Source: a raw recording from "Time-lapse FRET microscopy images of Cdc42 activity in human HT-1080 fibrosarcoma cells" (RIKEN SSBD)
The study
HT-1080 cells carrying one FRET biosensor each, Raichu-Cdc42 (11 recordings) or Raichu-Rac1 (8), were replated on collagen-coated glass for about 1 hour and filmed during spontaneous random migration. The collection was made to relate local GTPase activity to edge protrusion and retraction.

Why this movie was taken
It is one of the Raichu-Cdc42 recordings, not chosen for any event. The live cell is in 10% serum, with no stimulus or drug recorded. Widefield, 60x oil. Left, grey: CFP + FRET emission, the amount of membrane-targeted sensor, not activity. Right, same field and time: FRET/CFP ratio, reporting Cdc42 activity, blue (1.58) through green and yellow to red (1.95); brightness follows sensor intensity and very dim areas are black. The colour range is fixed within this movie only. Each panel is 99 µm wide, 0.329 µm per pixel. There are 121 consecutive frames; the interval is uncertain (archive 10 min, about 1 min more likely), so use frame numbers. Background was subtracted and channels smoothed, with no bleaching correction: slow whole-cell colour drift may be technical, fine speckle is noise, and ratios at dim edges or debris are unreliable.

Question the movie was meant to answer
How, if at all, does local Cdc42 activity relate to movements of the cell edge?

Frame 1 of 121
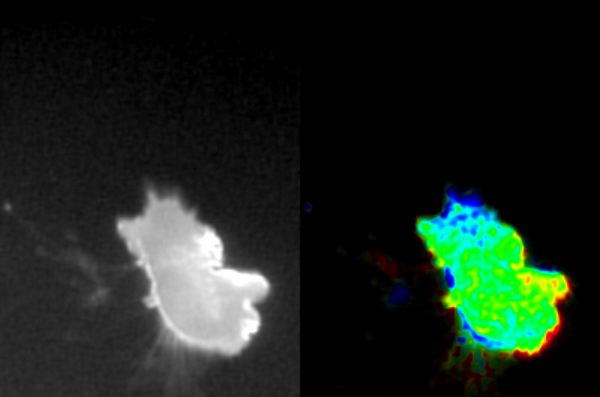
This HT-1080 fibrosarcoma cell, about an hour after replating on collagen, is spread and already polarised in shape, though one frame cannot say which edges are advancing. It crawls by pushing its membrane out with actin polymerisation, gripping collagen through integrins, and pulling in other edges with actomyosin. Cdc42, switched on by GEFs and off by GAPs, is known from other work to drive actin assembly through N-WASP and Arp2/3, to promote filopodia with formins, and to guide polarity through PAK and Par6. Raichu-Cdc42 joins Cdc42 and its PAK1 binding partner in one chain between CFP and YFP variants (PMC4970703), so its FRET ratio reports the local GEF/GAP balance; the recording asks whether that balance tracks edge movement.

The cell's upper end is thin, dim and drawn into spikes, and has the lowest ratio, which suits a margin being pulled off its adhesions better than an advancing front. The ratio is highest along the sensor-rich lobes and rim on the opposite, lower-right side, which are probably ruffles or blebs, where folded membrane brightens the sensor. Faint strands fanning from the smooth, low-ratio lower margin look like retraction fibres, suggesting that this margin also recently withdrew. Cdc42 activity therefore appears graded across the cell, from probable retracting sides to the lobed side, but the extreme rim values may partly be edge artefacts.

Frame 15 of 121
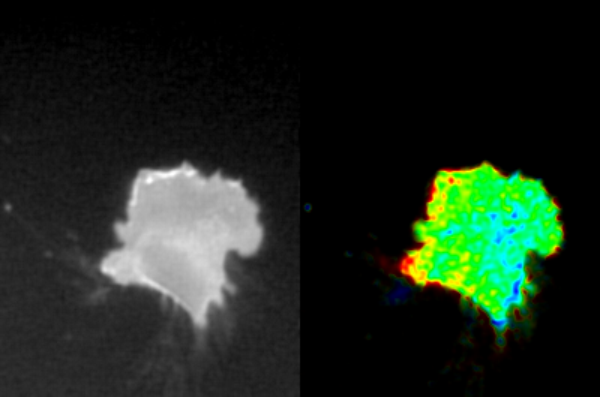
The cell has reversed its polarity: it built a broad lamella at its upper end while pulling in the lower-right lobe that was most active at the start. That lobe kept advancing, roughly 5 µm by frame 8, but Cdc42 activity at its outer margin was already fading from about frame 6. The margin read below the cell's average at frames 9–10 while still nearly fully extended, and by frame 13 the lobe had collapsed into a narrow tail, leaving strands on the collagen; the tail has since shortened. Cdc42 activity therefore fell before most of the withdrawal, probably as GAPs outpaced GEFs, with actomyosin then peeling off weakened adhesions, though neither is visible here.

The spiky, low-ratio upper end withdrew by frame 3, leaving faint strands, before that side re-expanded with a higher ratio. The left flank became active early, at its corner by frame 6, and now pushes out a small lobe there, so high activity may mark a new protrusion site. This is correlation, not cause.

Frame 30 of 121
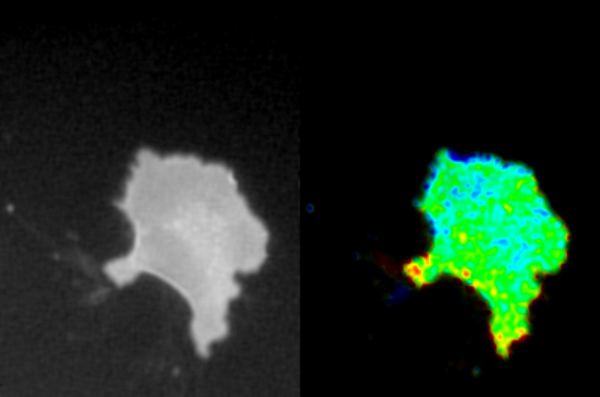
The cell has restarted protrusion at its former tail, so the polarity reversal I described was not settled. The tail was pointed and low in ratio at frame 15; its right side became active at frame 17, just before its tip began to advance, and by frames 20–23 it had re-expanded into a blunt lobe with its highest activity at the tip. It then narrowed but kept lengthening, about 11 µm in all. Renewed GEF activity there probably promoted actin assembly and fresh adhesion.

The upper-left flank shows the opposite phase: it bulged outward nearly 4 µm until frame 24, although its Cdc42 patch, strong near frame 17, was already weakening. The patch was gone by frames 25–26 with the flank still extended, and the flank had partly withdrawn by frame 30. A flare across the whole cell in frame 23 alone is probably technical. The small left lobe's activity fell to about the cell's average by frame 20 as it began to shrink to a spike; activity returned by frames 22–25, before the lobe regrew.

The match is imperfect: the concave margin between lobe and tail, probably held by actomyosin tension, is patchily active without protruding.

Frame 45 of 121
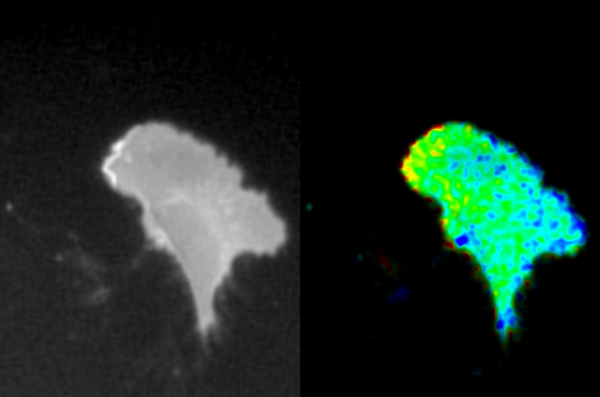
The cell is consolidating one front at its upper-left corner and letting its other protrusions go, so the tail lobe I described as restarted proved short-lived. The corner began to round out by frames 33–34 with a ratio near the cell's average; Cdc42 activity rose there at frames 35–36, before most of its advance. The corner then pushed out roughly 8 µm by frame 45, with a bright rim of sensor, probably ruffled membrane, from frame 37. The high ratio now extends several micrometres inward, so it is not just an edge artefact; local GEF activity is probably sustaining actin assembly there.

The tail stayed active and blunt through frame 37. Its activity declined from frame 38 but was still slightly above the cell's average when it began to shorten at frame 41; it then narrowed to a low-ratio point, leaving retraction fibres. The right lobe advanced with modestly raised activity that had faded by frame 42, when it stalled, and its rim now reads low.

The left lobe follows the same order on a faster scale: its activity faded from frame 33, it narrowed, read low by frame 36, and collapsed to a strand at frame 37. Loss of Cdc42 activity therefore accompanies these withdrawals closely, while actomyosin tension probably does the pulling.

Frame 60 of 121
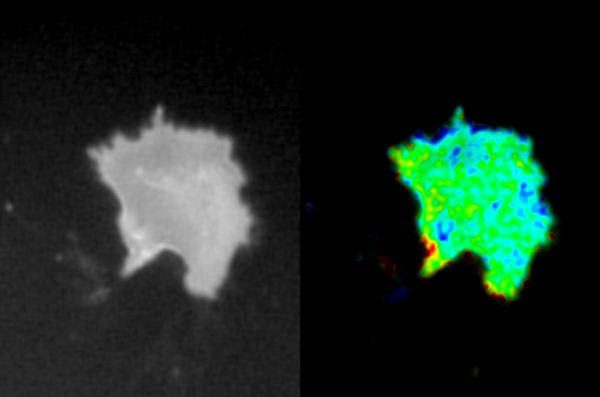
The front I described as consolidating proved transient: the cell lost it and is now splitting its protrusive activity between two lower lobes. The upper-left corner advanced about 6 µm by frames 51–53 with Cdc42 activity sustained at a high level until about frame 51. Activity there then faded as the corner stalled, nearing the cell's average by frame 57 with the corner still extended, and the low-ratio upper margin then withdrew into scallops and a spike by frame 60, probably where adhesions held on.

The right lobe, whose rim already read low at frame 45, pulled in about 10 µm by frame 50, again fitting a fall in activity before retraction. The tail shortened roughly 12 µm by frame 53, then stopped; its tip regained activity from about frame 55 and broadened into a blunt lobe without lengthening, a weaker repeat of the earlier tail rescue. The left flank was active from about frame 46 as it grew a pointed lobe, roughly 12 µm by now.

The cell-wide ratio also rose slightly near frame 50, so these local differences are stronger evidence than absolute values.

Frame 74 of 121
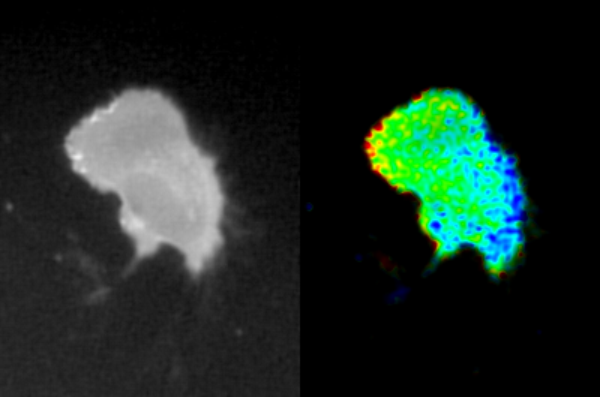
The cell has resolved its competing protrusions into one upper-left front and a retracting right flank. The front I described as lost revived, while both lower lobes failed. The scalloped upper margin began filling out by frames 62–64, when its edge was low to average in ratio, and smoothed into a broad lamella by frame 68; its upper-right corner advanced 3–4 µm while below the cell's average. Cdc42 activity jumped at the upper-left corner at frame 68, with a ruffle-like rim, before most of that corner's roughly 7 µm advance. Cdc42 therefore probably drives or reinforces the corner's advance but did not start all of the spreading; Rac could have begun it, but is not measured here.

The right flank was low by frame 65, before most of its roughly 8 µm withdrawal; its upper corner lost its gain and was pulled in between frames 69 and 72, and fibres trail behind. The left lobe was still active when it stopped growing, then dimmed by frame 68 and thinned to a strand. The tail shortened about 6 µm between frames 66 and 73 with its ratio down to the cell's average; only its dim outermost rim stayed high, which is unreliable.

Channel misalignment could exaggerate opposite rims, but the gradient now spans the cell, consistent with front–rear polarity.

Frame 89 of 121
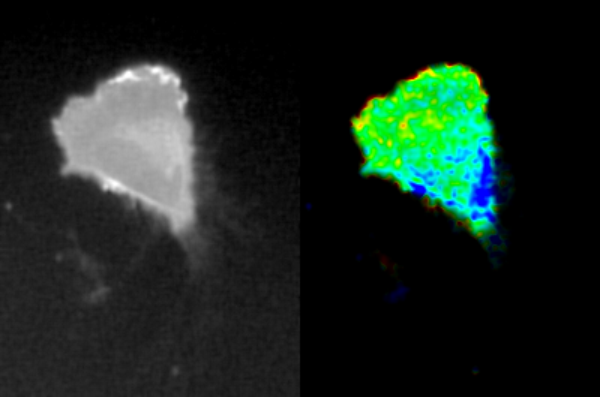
The cell keeps its front–rear polarity and now migrates as a wedge, while shifting its strongest protrusion from the upper-left corner to the top. The corner crept out about 4 µm by frame 84 with sustained Cdc42 activity, then stalled while still moderately active, so activity alone does not ensure advance.

The top was low to intermediate in ratio and barely moving at frames 79–81. Its ratio had risen by frame 83, just before a roughly 7 µm advance through frame 89, and ruffle-like folds spread along it. Local GEF activity probably supports this new actin assembly; the rise there exceeded the small cell-wide rise.

The right flank, still lowest in Cdc42 activity, withdrew about 9 µm, leaving retraction fibres. The left lobe's remnant was absorbed into a straight margin, probably under actomyosin tension. The tail held until frame 84, then shortened about 12 µm by frame 89 as its ratio fell below the cell's average, consistent with adhesions releasing late. Unlike earlier short-lived fronts, this polarity has lasted since about frame 69 and moves the whole cell.

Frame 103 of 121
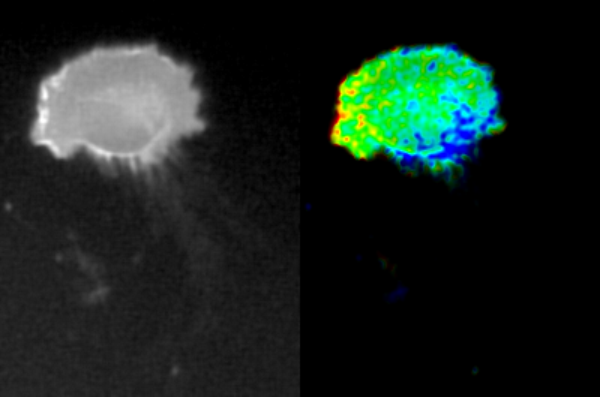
The cell has released its tail and moved its main front from the top back to the left corner, turning from a wedge into a broad fan. The tail crept in slowly and narrowed to a knob by frames 94–96. It split into strands at frame 98, then collapsed roughly 15 µm by frame 101, leaving retraction fibres along a curved rear. Such a slow-then-sudden release suggests actomyosin tension finally breaking the last adhesions. The knob kept an intermediate ratio while the adjoining rear was lowest, so the tail tip remains an exception.

The left edge barely moved until Cdc42 activity rose there at frame 96; it then advanced about 6 µm, with ruffle-like membrane and activity spreading inward. The top lost its high rim around frame 96 and stalled by frame 98.

The upper right flank, however, re-expanded roughly 5 µm by frame 98 at mostly low to intermediate ratio, before becoming jagged. High Cdc42 activity is therefore not required for every advance; Rac or relaxed tension could contribute.

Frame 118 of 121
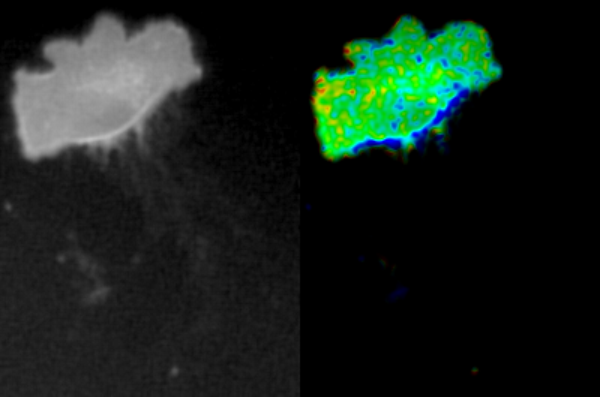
The cell keeps its polarity but broadens its front from the left edge across the whole top. The left edge advanced roughly 5 µm by frame 111, then nearly stalled; its ruffle-like rim had faded, and its Cdc42 activity fell but stayed above the cell's average.

The top, intermediate in ratio at frame 105, pushed out about 6 µm by frame 111 and split into lobes. The notches lagged behind, probably held by adhesion or tension while actin assembly drove the lobes. The middle lobe gained only patchy Cdc42 activity, and the upper-right lobe advanced about 9 µm over the interval, including a push between frames 111 and 115, with a ratio near the cell's average: another protrusion without a strong patch.

The already low-ratio lower-right flank withdrew about 12 µm, roughly half of it by frame 108 and most by frame 113, leaving a smooth rear with retraction fibres, probably under actomyosin tension. Its low-ratio band may be exaggerated by thin, dim membrane, but low Cdc42 activity marks this sustained rear throughout. In other fibroblasts, active Cdc42 is likewise found in nascent protrusions and not in retracting tails (PMC10881163).

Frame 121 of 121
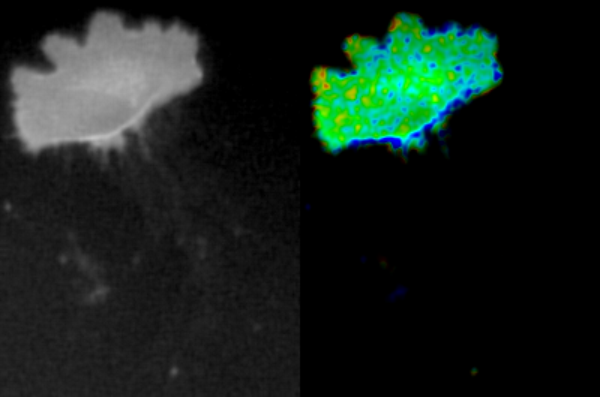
The cell is making only small edge adjustments while keeping its left–right Cdc42 gradient. Its left small lobe lengthened about 2 µm and the middle lobe crept forward, both with active patches at their tips, while the left edge, still the most active region, hardly moved. The upper-right margin partly filled its notch but became serrated, and its low-ratio rim at frame 121 is too recent to predict withdrawal. The lower-left corner withdrew 2–3 µm as its activity slipped from slightly above to about the cell's average, while the smooth rear nearly held position, probably under actomyosin tension against adhesions its remaining fibres still grip.

Across the recording, high Cdc42 activity accompanied protrusion and low activity accompanied retraction, but the link was not strict. Single episodes show activity changing before an edge moves, yet over the whole edge the two match best at the same time or with activity one to two frames later. Cdc42 therefore probably helps build and keep a front once it is moving, at least as much as it starts one, while Rac, adhesion and tension, unmeasured here, probably help decide whether the edge moves. One unperturbed cell cannot establish cause.

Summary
The cell crawls by assembling actin at some edges while adhesions hold and actomyosin pulls in others; Cdc42, controlled by local GEF/GAP balance, helps position that assembly. Here it switched from competing protrusions to sustained polarity, moving about 71 µm overall. In frames 1–15 it built an upper lamella while its lower-right lobe lost activity and collapsed. In frames 15–60 the tail, left lobe, right lobe and upper-left corner took turns extending and failing; the tail re-extended once (frames 15–23) and later held and broadened (55–60). The upper lamella spread by frame 68, and from about frame 69 the cell kept an active upper-left side and a low-activity right flank, a gradient it had already shown more briefly near frame 49. It then travelled as a wedge, released its tail at frames 98–101, and became a fan by frame 103. By frame 121 its front had split into lobes opposite a smooth, low-ratio rear. Actin, myosin and adhesions were not imaged, so their roles are inferred.

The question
The movie answers this partly: local Cdc42 activity tracks edge movement but does not strictly predict it. Along the whole edge, activity relative to the cell's average correlates with edge velocity (r about 0.5). The most active fifth of the edge was advancing about 66% of the time and retracting 13%; the least active fifth was retracting about 70% and advancing 11%. Activity rose before most of the advance at the upper-left corner (frames 35–45; 68–74) and top (83–89), and fell before most withdrawal in the lower-right lobe (9–13) and left lobe (33–37). But overall the match is closest at the same time or with activity one to two frames after the edge moves, in this cell and two others from the set, so Cdc42 is not a general leading signal here. Exceptions include upper-right edges that advanced at low or average ratio (60–67; by 98; 103–118) and an upper-left corner that stalled while active (84–90). Elsewhere, Cdc42 also stayed active as fibroblast edges retracted after growth factor removal (PMC4766498). Edge artefacts, whole-cell ratio flicker and the uncertain interval limit timing; an unperturbed cell cannot show cause.

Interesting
1. The tail regained activity and broadened instead of retracting (frames 15–23, 55–60). New adhesions might recruit a Cdc42 GEF and rescue it. The rescues are clear, the second without lengthening; the mechanism is a guess. Test by imaging paxillin with the sensor, using a binding-dead sensor as control, and inhibiting or depleting candidate GEFs.

2. Competing protrusions gave way to lasting polarity near frame 69. Actomyosin at the right flank might have suppressed rival fronts, or one front might have outcompeted them. I am confident of the switch in this cell, not its cause. Test by imaging myosin and RhoA, and by local ROCK inhibition or optogenetic Cdc42 activation.

3. By frame 121 the front had split into lobes, the left ones roughly 16 and 20 µm apart with active tips. Adhesions in the notches, or self-organised Cdc42 patches, could set this spacing. The lobes are clear; regular spacing is doubtful from three tips. Test with adhesion markers, patterned collagen and more cells.

